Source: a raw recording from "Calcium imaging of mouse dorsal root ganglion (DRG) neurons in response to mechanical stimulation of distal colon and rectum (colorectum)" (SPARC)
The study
The authors keep T12 to S1 ganglia connected to the mouse colorectum ex vivo, stimulate the colorectum mechanically (distension, mucosal shear) and chemically, and image the ganglia to find which sensory neurons respond and where they lie.

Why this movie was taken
It is one of many recordings, one ganglion and stimulus each, not selected for its content. It shows the S1 ganglion of a male mouse, 25.8 weeks, saline group. VGLUT2 neurons express GCaMP6f (brighter when calcium rises); widefield. The file name indicates mucosal shear, fluid flow along the colorectal lining; onset times are not recorded. Only a small share of a ganglion's neurons serve the colon. Top: fluorescence, reduced in size. Bottom: same field, aligned, each spot's rise over its baseline relative to its surroundings (black none, white 4%), lightly smoothed in space and time. It hides field-wide changes; focus shifts, movement or debris can light it up, and rings or crescents during shifts are probably dust. 175 frames, 0 to 34.8 s, one kept in 12 of 2100, so brief events can be missed. Scale not recorded; the record's pixel size and frame rate do not fit this file.

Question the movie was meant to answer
Do any neurons in this ganglion change their calcium signal during the recording, and if so where and when?

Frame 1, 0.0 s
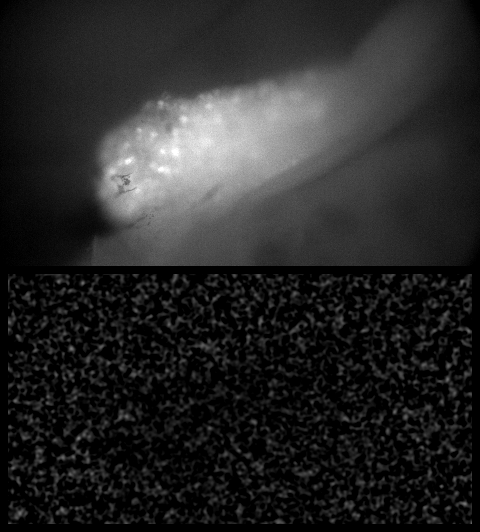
The S1 dorsal root ganglion houses the cell bodies of sensory neurons, each with one axon that splits toward the periphery and the spinal cord. In mice, the few that serve the colorectum mostly reach it through the pelvic nerve. Fluid shear on the lining can open mechanically gated channels in mucosal endings, or act through transmitters from epithelial cells, and the resulting spikes travel to the ganglion. As spikes invade a soma, voltage-gated channels admit calcium, GCaMP6f brightens, and pumps and buffers then return calcium to rest over roughly a second or more. Somata have almost no synapses with each other, so a response should appear as separate cell-sized flashes rather than a spreading wave.

At this moment the ganglion looks quiet. Discrete bright somata cluster toward its blunt end, while out-of-focus neurons probably supply much of the diffuse glow along the body, which narrows into a dimmer nerve or root. Steady brightness alone does not mean firing: it can reflect more GCaMP6f, higher resting calcium or better focus. The change map holds fine speckle across ganglion and background alike. At most one faint patch near the blunt end is arguably distinct from it, so no neuron shows a clear calcium rise yet. Whether shear has begun cannot be told.

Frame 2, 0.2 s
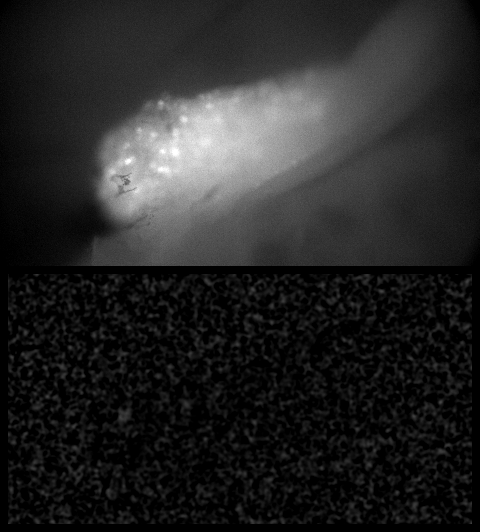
The ganglion still shows no convincing calcium response, but one place near its blunt end is worth following. A faint, roughly soma-sized patch stands slightly above the speckle in the change map, next to a small bright soma and two to three soma-widths from the dark debris. It keeps the place of the weak patch at 0.0 s.

If the patch is a neuron, its calcium is probably only just above baseline, either from a spike or two or because it is recovering from activity before the recording began. It is no brighter than the first frame's speckle, and smoothing links the two frames, so noise or a slight focus difference on that soma could also explain it. A firing neuron should brighten further or fade smoothly while keeping its place and size. The other bright somata hold steady, consistent with resting calcium.

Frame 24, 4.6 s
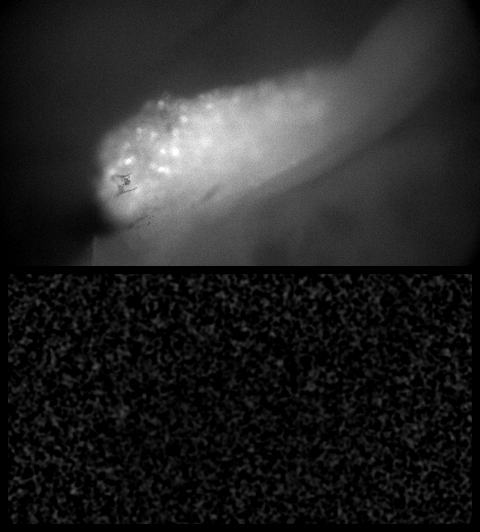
The ganglion stays quiet for these four seconds: no soma shows a calcium rise that clearly exceeds the speckle, and the bright cell bodies at the blunt end keep their resting brightness. If shear has begun, it has driven no detectable firing in the neurons in view. Spikes too few to lift GCaMP6f above the noise, or neurons deep in the blurred part of the ganglion, could still be missed.

The faint patch neither grows nor fades smoothly as a single calcium transient should. It hovers around 0.6% above baseline, weakens, recovers at about 3.2 s, and is only just above the speckle at 4.6 s. Its return to the same place makes pure random noise unlikely. The tissue barely moves and the debris lies well away, so shifts against the debris edge are a poor explanation. A neuron firing occasional single spikes could do this, but so could one soma slowly dimming relative to its neighbours, so it does not yet count as a response.

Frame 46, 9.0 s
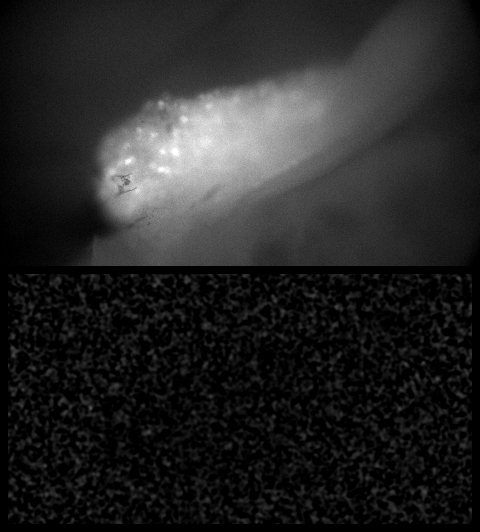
The ganglion shows no convincing calcium response through 9.0 s. The bright somata keep their resting brightness, and no cell stands out from the speckle with the sharp rise and slower decay expected after a burst of spikes. If shear has begun, it has not driven detectable firing in the neurons in focus.

The faint patch I have been following never grows. It flickers in and out of the speckle from about 6 s, but averaged over time it persists, sinking slowly to about 0.5% above baseline. Its soma is losing brightness somewhat faster than the tissue around it. A neuron with slightly raised calcium settling back to rest could look like this, but so could fading of the indicator or slight defocus of that soma. So slow a drift carries no sign of spike bursts.

At 9.0 s another weak spot appears near the cluster of bright somata, no stronger than the background flicker. It would need to persist and brighten to count as a response.

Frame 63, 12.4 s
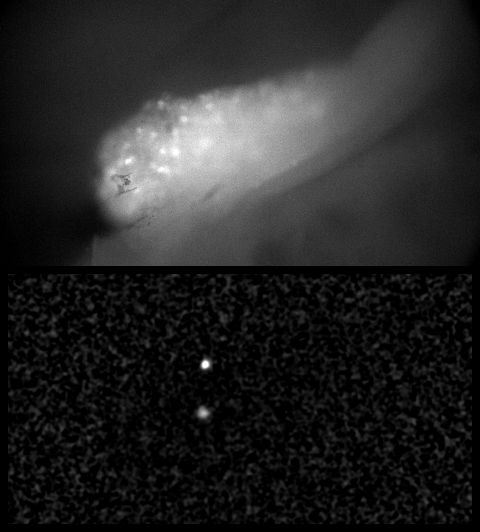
Two neurons have very probably begun to fire, the first convincing calcium responses in this recording. Each appears as a separate, round, soma-sized rise: one at the ganglion's upper margin, already about 7% above rest, the other deeper in the body beside the bright cluster, weaker at about 3.6% and more diffuse. The diffuse cell probably lies below the focal plane, where blur and surrounding glow dilute its signal, so its smaller rise need not mean fewer spikes.

Both cells are within noise of rest at 11.8 s and rising by 12.0 s, so their onsets fall within about 0.2 s and their order cannot be resolved. The deeper cell climbs first: by 12.0 s it has gained two-thirds of its 12.4 s rise, the margin cell only a fifth. Such speed fits calcium entering during spike bursts. The deeper cell also shows a slight rise of about 0.6% near 10.6–11.2 s, perhaps a few earlier spikes. The neighbouring bright somata do not light up, which argues against movement or refocusing. Near-simultaneous onset in separated cells suggests a shared drive, plausibly shear reaching both endings, but its timing is unknown.

The weak spot seen at 9.0 s did not persist, so it was probably noise.

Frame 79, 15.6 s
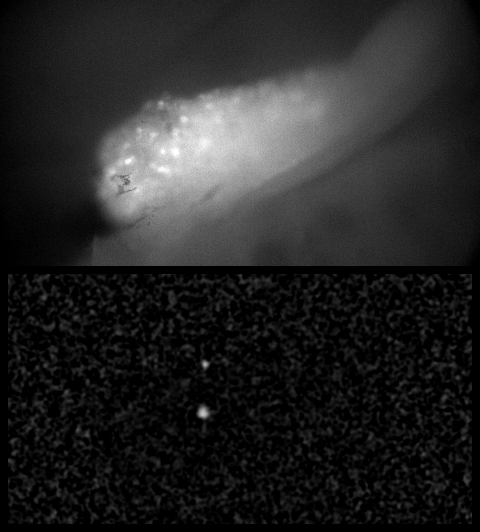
Both neurons have now fired for seconds, but their calcium signals part ways: the margin cell is shutting down while the deeper one stays active. The change map hides the margin cell's peak above its 4% ceiling, but its fluorescence tops out about 18% above rest near 12.8–13.0 s and is already declining by 13.6–14.0 s. It falls to about half by 14.6 s and to roughly 3% by 15.6 s. This fast fall, with a time constant near one second, suggests its spiking slowed or stopped, leaving pumps and buffers to clear the calcium.

The deeper cell reaches about 5% by 13.0 s, holds there to about 14.4 s, dips to about 3.6% near 15 s, and is still about 4% above rest at 15.6 s. Continued spiking is the likeliest cause, although slower calcium clearance could also prolong its signal. If one stimulus drives both, the endings may adapt at different rates, but its time course is unknown. The fixed, soma-sized spots and steady neighbours strengthen the case for real neuronal responses over movement. No third cell joins them.

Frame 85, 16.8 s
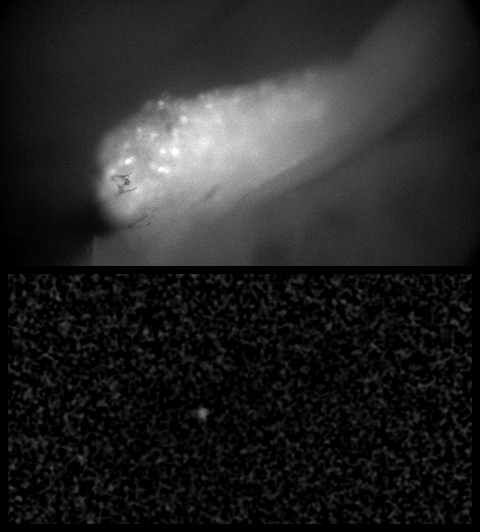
Both neurons are now recovering, as the deeper cell follows the margin cell back toward rest. The margin cell's GCaMP6f signal dwindles through 16.2 s and sinks into the map's speckle at about 16.4–16.6 s, within about 1% of rest; a small residue below the speckle remains possible. The deeper cell dims steadily from 15.6 s to roughly half its brightness by 16.8 s, about half as fast as the margin cell did, without moving or spreading.

A steady fall with no new steps up suggests that spiking has stopped or become sparse, leaving pumps and buffers to remove calcium faster than it enters. My earlier emphasis on continued spiking in the deeper cell therefore applies at most until about 15.6 s. The staggered recovery could mean that the shared drive ended and the two somata clear calcium at different rates, or that the margin cell's ending adapted first. Without stimulus times, the movie cannot separate these. No other neuron joins.

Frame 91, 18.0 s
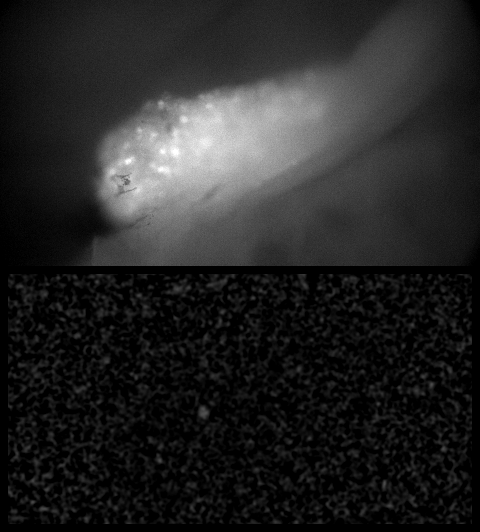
The deeper neuron's recovery has stalled above rest. Its GCaMP6f signal dims further to about 17.4 s, then holds near 1.5%, about a third of its peak, through 18.0 s, perhaps a touch broader and brighter at the end, though that is within the flicker. The soma keeps its place, and the margin cell stays lost in the map's speckle.

Simple clearance should keep falling, so a plateau suggests that calcium entry again roughly balances removal, probably because the ending still fires sparsely. My suggestion that spiking had stopped is therefore less secure for this cell. Alternatively, after a long burst, mitochondria can release stored calcium slowly and hold a soma above rest, as known from other sensory neurons. A renewed climb would favour spiking, and a slow smooth decline would favour residual calcium. The margin cell may keep a trace of about half to one percent, close to the limit of detection and only about a twentieth of its peak, so any continuing drive excites it little if at all. No other neuron joins.

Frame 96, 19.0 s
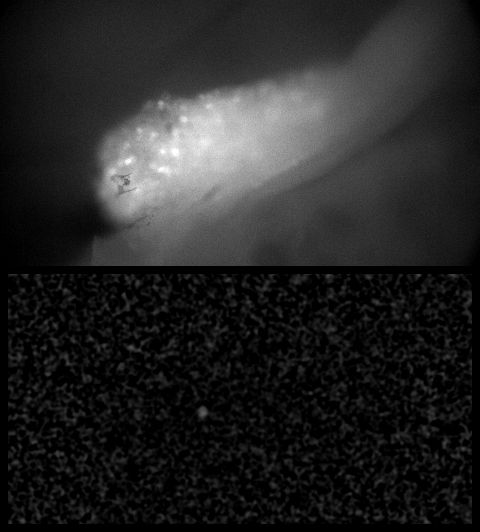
The deeper neuron still holds its calcium above rest, so the plateau that began near 17.4 s has lasted over a second and a half without net decline. Its GCaMP6f signal weakens a little around 18.2–18.8 s and regains strength by 19.0 s, in the same soma-sized spot. That dip and recovery are barely larger than the flicker, so they are not clear evidence of a new burst.

Calcium entry or release must still roughly match removal. Sparse continuing spikes would do this, and the slight recovery leans that way, but mitochondrial release can also hold a nearly flat plateau for many seconds, so my earlier test based on a smooth decline was too strict. The margin cell is at or within about half a percent of rest, and no other soma joins. A brief streak at 18.2–18.4 s lies off the ganglion, probably drifting debris, not a neuron.

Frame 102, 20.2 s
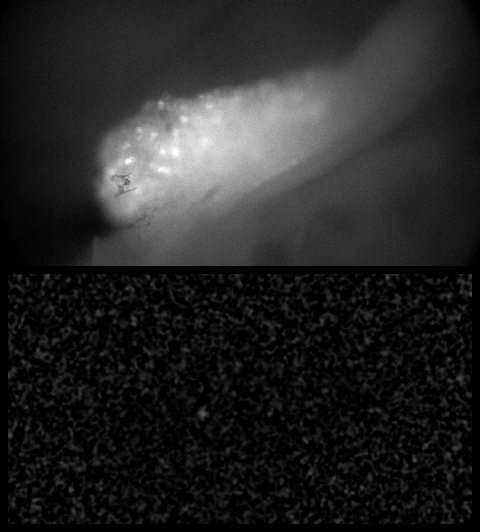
The deeper neuron's calcium is drifting back toward rest, but slowly. Its GCaMP6f signal holds through about 19.4 s, then weakens unevenly and by 20.2 s is smaller, dimmer and only modestly above the speckle, still in the same place. The slight strengthening at 19.0 s led to no renewed climb, so it gives little support to the fresh spiking I leaned toward.

Calcium removal now probably just outpaces entry or release. This low tail has lasted close to three seconds, far slower than the cell's earlier fall from 15.6 to 16.8 s. Mitochondria gradually giving back calcium taken up during the burst would fit, as would an ending whose sparse firing is dying away; a signal this close to the noise cannot separate them. The margin cell stays at baseline and no other soma responds, so whatever drive remains, if any, is not recruiting further neurons in view.

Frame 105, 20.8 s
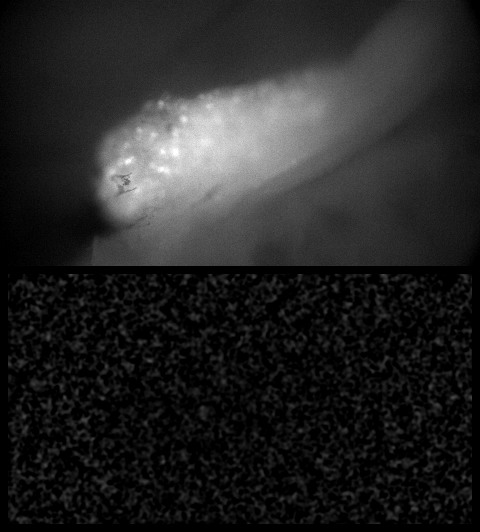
The deeper neuron has come close to resting calcium in a response that began about nine seconds ago. Its GCaMP6f signal is still a small, distinct spot at 20.2–20.4 s, about 1% above rest, softens at 20.6 s, and by 20.8 s is a faint soma-sized smudge hardly above the speckle, in the same place. One dim frame is within the flicker, so it does not prove that the tail has ended.

No step up interrupts this last fall, so calcium removal is probably now winning and any late firing has become very sparse or stopped. A plateau followed by a final drop is what mitochondria running out of stored calcium would give, as described in other sensory neurons, but an ending falling silent would look much the same. The margin cell came within about 1% of rest more than four seconds earlier and is now at baseline, so the two neurons differ mainly in how long their responses last. No other soma responds.

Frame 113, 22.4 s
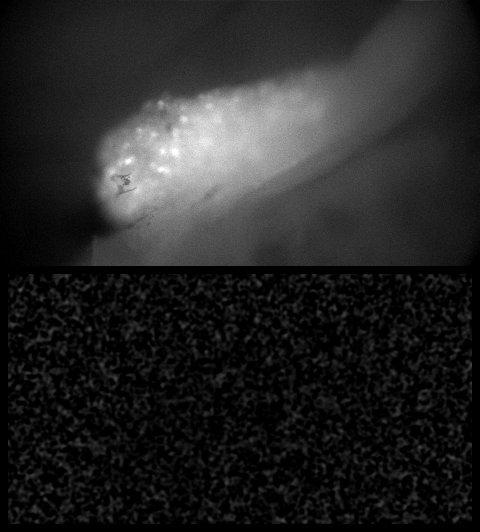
The deeper neuron's tail ends in this interval, and the ganglion looks quiet again. Its GCaMP6f signal lingers at about 1–1.5% through 21.0–21.4 s, then drops from about 21.6 s to roughly 0.4%, which the change map cannot separate from speckle. Pumps and buffers have therefore brought its calcium very near rest, roughly ten seconds after onset. This ending fits either a drained mitochondrial store or an ending that has stopped firing, so the cause of the slow tail stays open. Occasional single spikes could still be hidden in the noise.

A weak spot just inside the upper margin, a soma-width or two from the margin cell, shows at 21.8 s and again faintly at 22.4 s in the same place. That repeat makes pure noise less likely, but it stays near 0.5% and does not build up as a spike burst would, so I do not count it as a response. With the resting somata steady, any stimulus still present is not driving detectable firing in view.

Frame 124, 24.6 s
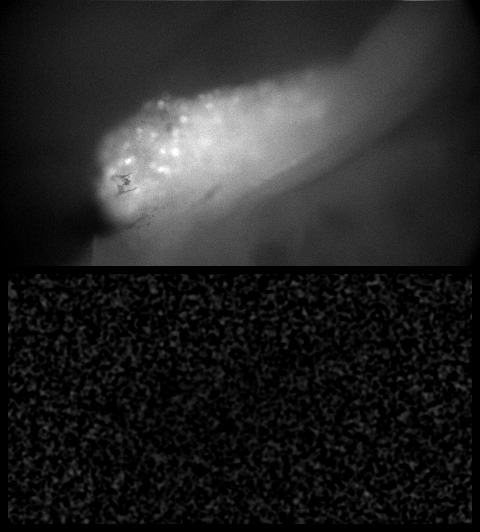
Neither responding neuron has visibly fired again, and no new soma has joined them, so the ganglion stays quiet through 24.6 s. The resting somata hold their brightness, and the change map shows mostly speckle of similar strength across ganglion and background. The deeper neuron has now spent about three seconds without a distinct rise and the margin cell over five seconds at baseline, so both have stayed at or near resting calcium rather than merely pausing between bursts.

The faint spot just inside the upper margin appears again at 24.2 s, where it was at 21.8 and 22.4 s. It flickers with the noise, but averaged over time it holds near 0.5%, so noise alone is a poor explanation. Its soma is not clearly brightening; rather, the surrounding tissue has dimmed slightly while it has not. Sparse spikes or uneven fading and focus could both do this, and without a transient it is not a response.

The silence of the two responders could mean that the stimulus has ended, that the endings have adapted, or that remaining spikes are too sparse for GCaMP6f to reveal; without stimulus times, these cannot be separated.

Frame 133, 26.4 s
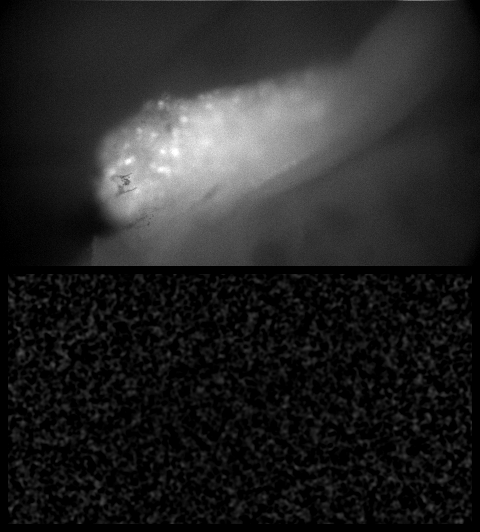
The ganglion remains quiet through 26.4 s, with no neuron showing a calcium transient. The margin cell and the deeper cell both stay lost in the speckle, about seven and five seconds after their last traces faded, and the resting somata hold their brightness. The faint spot just inside the upper margin still cannot be picked out in most single frames, yet its time-averaged level stays near 0.5% with no burst or decay. That steadiness looks more like a slow drift of one soma against its fading surroundings than like repeated spikes.

The speckle is slightly weaker over the bright ganglion body than over the background, as expected where more light reduces relative noise. A modest calcium rise in a focused soma there should therefore stand out, although diffuse glow would still dilute the signal of a deep cell.

Both responders' calcium has probably stayed near rest, with little or no firing. The silence still cannot distinguish a stimulus that has ended from endings that have adapted to it.

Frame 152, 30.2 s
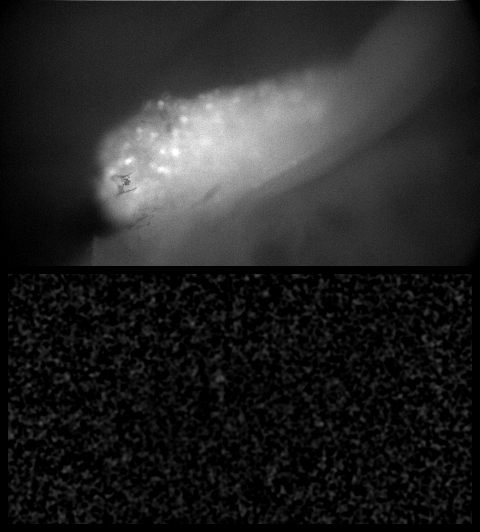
Neither of the neurons that fired near 12 s has responded again. The deeper and margin cells both stay at baseline through 30.2 s. What becomes easier to see is the weak spot just inside the upper margin, a soma-width or two from the margin cell and well away from the deeper one. It is uncertain at 27.6–27.8 s, distinct by about 29 s, and stays in the same place through 30.2 s at about 0.7%.

This is not a fresh onset. The spot has been creeping up since at least 21.8 s, and the soma's light relative to its surroundings has drifted upward since early in the recording. Its own brightness has hardly changed; the surrounding tissue has lost about 1%. A slow rise in resting calcium, or sparse spikes, could offset the fading in this one cell, but indicator that fades less here, or a slight focus change, would look the same. The gradual drift differs from the steep climb near 12 s and gives no evidence of a drive shared with the earlier responders.

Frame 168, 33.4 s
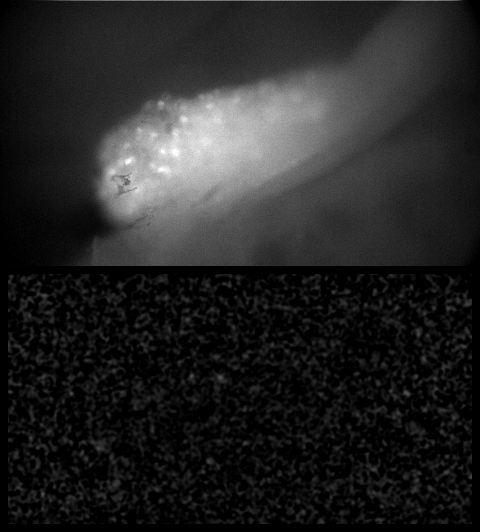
One soma just inside the upper margin keeps a weak relative GCaMP6f rise, with no sign of a burst. From 30.2 to 33.4 s the signal stays in one soma-sized place: clearer at 30.8 s, weaker at 31.2–31.8 s, strongest near 1% at 32.8–33.0 s and weaker again at 33.4 s. These swings are close to the flicker, but the persistence argues against random noise. Sparse spiking, with each calcium entry roughly matched by removal, would fit, whether driven from the ending or spontaneous. So would a slow drift, because the soma's own light is nearly constant while the tissue around it fades, and drift is the simpler reading.

The spot is separate from both earlier responders, which remain at baseline.

A second weak spot appears nearby at 33.4 s, toward the blunt end, but it must persist to count. No widespread recruitment is visible, so a renewed strong drive is unlikely.

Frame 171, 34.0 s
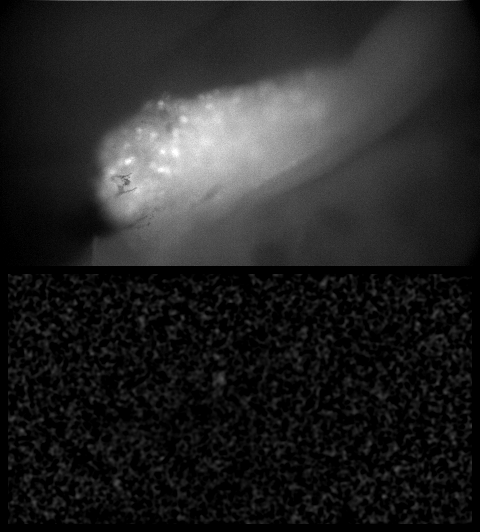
The soma just inside the upper margin still stands slightly above its surroundings, and nothing suggests that it is starting a burst. Its GCaMP6f patch softens at 33.6 s, then stays visible through 34.0 s in the same place, somewhat broader but no brighter. These differences are within the flicker, so the broadening need not mean more calcium.

The signal has grown only gradually over more than ten seconds, without a steep climb or a clear decline, unlike the burst responses near 12 s. A slow relative drift from uneven fading or focus is the simplest explanation. Sparse spikes, each adding calcium about as fast as the cell removes it, or slow release from stores, cannot be excluded.

The second spot near it survives to 33.6 s but is lost by 33.8 s, so it fails the persistence test and is probably noise. With the other somata steady, no broader recruitment is detectable.

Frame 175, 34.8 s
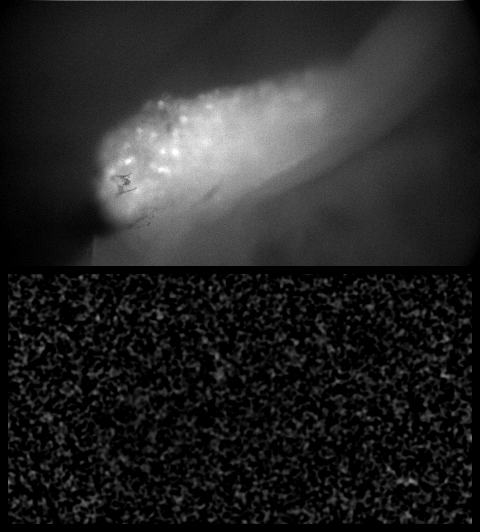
The ganglion ends the recording with no neuron in a clear calcium transient. The weak spot just inside the upper margin holds its place through 34.6 s and remains at a similar level at 34.8 s, where it is harder to pick out because the speckle strengthens everywhere, even off the ganglion, probably since smoothing has fewer frames to average. Over the whole recording this soma's own GCaMP6f light has stayed within about 0.3%, while the tissue around it has faded by about 1.5%. In a distension recording of the same field, the same place drifts upward in a similar, weaker way. Uneven fading or focus therefore explains it better than firing, although a slow calcium rise cannot be excluded.

No other soma joins; the brighter fleck at 34.8 s lies off the ganglion.

Overall, two neurons gave convincing responses near 12 s. The margin cell was within about 1% of rest by 16.6 s, and the deeper cell's tail ended at about 21.6 s. So few responders fits sparse colonic innervation, and S1 held only about 8% of the colorectal afferents in a similar mouse preparation (PMC6513768), but without stimulus times shear cannot be named as the cause.

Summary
The S1 ganglion holds sensory neurons whose endings turn stimuli into spikes. As spikes invade the soma, calcium enters through voltage-gated channels and GCaMP6f brightens, then pumps and buffers restore rest. The ganglion gave no convincing response until about 12.0 s, when a neuron at the upper margin and a deeper one beside the bright cluster began to rise within about 0.2 s of each other, probably from spike bursts. The deeper cell climbed faster at first and may have given a slight rise near 11 s. The margin cell peaked about 18% above rest near 13 s, hidden by the map's 4% ceiling, was already falling by 14 s, and came within about 1% of rest by 16.6 s. The deeper cell held about 5% until 14.4 s, fell from 15.6 s, stayed near 1.5% from about 17.4 s and ended its tail at about 21.6 s. A faint patch inside the upper margin, detectable from about 21.8 s and clearer from 29 s, sits apart from both. Its soma does not brighten; its surroundings fade, so it is probably slow drift, not a response.

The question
Yes: two neurons changed their calcium signal, and the movie answers this clearly for cells in focus. The frame at 0.0 s shows neither response, 12.4 s shows both, 20.2 s shows only the deeper cell's residue, and 26.4 s shows both gone. Their fixed round shapes, steep rises and steady neighbours, with almost no tissue movement, argue against artefact. The late patch, and an early one near the blunt end that slowly sinks, are gradual drifts of about 1% without transients. Both places drift the same way in a distension recording of the same field, so neither is counted. Weak, brief or deep responses may be missed. Without stimulus times, the movie cannot show whether shear drove either neuron.

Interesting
The two neurons start together, although DRG somata have almost no synapses. A shared stimulus seems likeliest, but chance or coupling through satellite glia is possible. In the distension recording the deeper neuron fires at least twice while the margin cell stays silent, which argues against tight coupling between them. I am confident of the timing, not the cause. Repeated, time-stamped shear, with and without a gap-junction blocker, would test it.

The deeper neuron is active in both recordings, the margin cell only in this one. If both stimuli drove them, the deeper cell would respond to shear and distension, a muscular-mucosal pattern that an earlier study did not find in S1 (PMC6513768), and the margin cell would fit a mucosal afferent. Spontaneous firing of the deeper cell is an alternative. Repeating both stimuli, with unstimulated periods, would decide.

The deeper neuron keeps a calcium tail about a third of its peak for several seconds, while the margin cell keeps at most a trace until about 19 s. This could be sparse firing in a slowly adapting ending or mitochondrial calcium release. The tail is clear; its mechanism is open. Recording spikes alongside calcium, and blocking mitochondrial sodium–calcium exchange, would separate these.

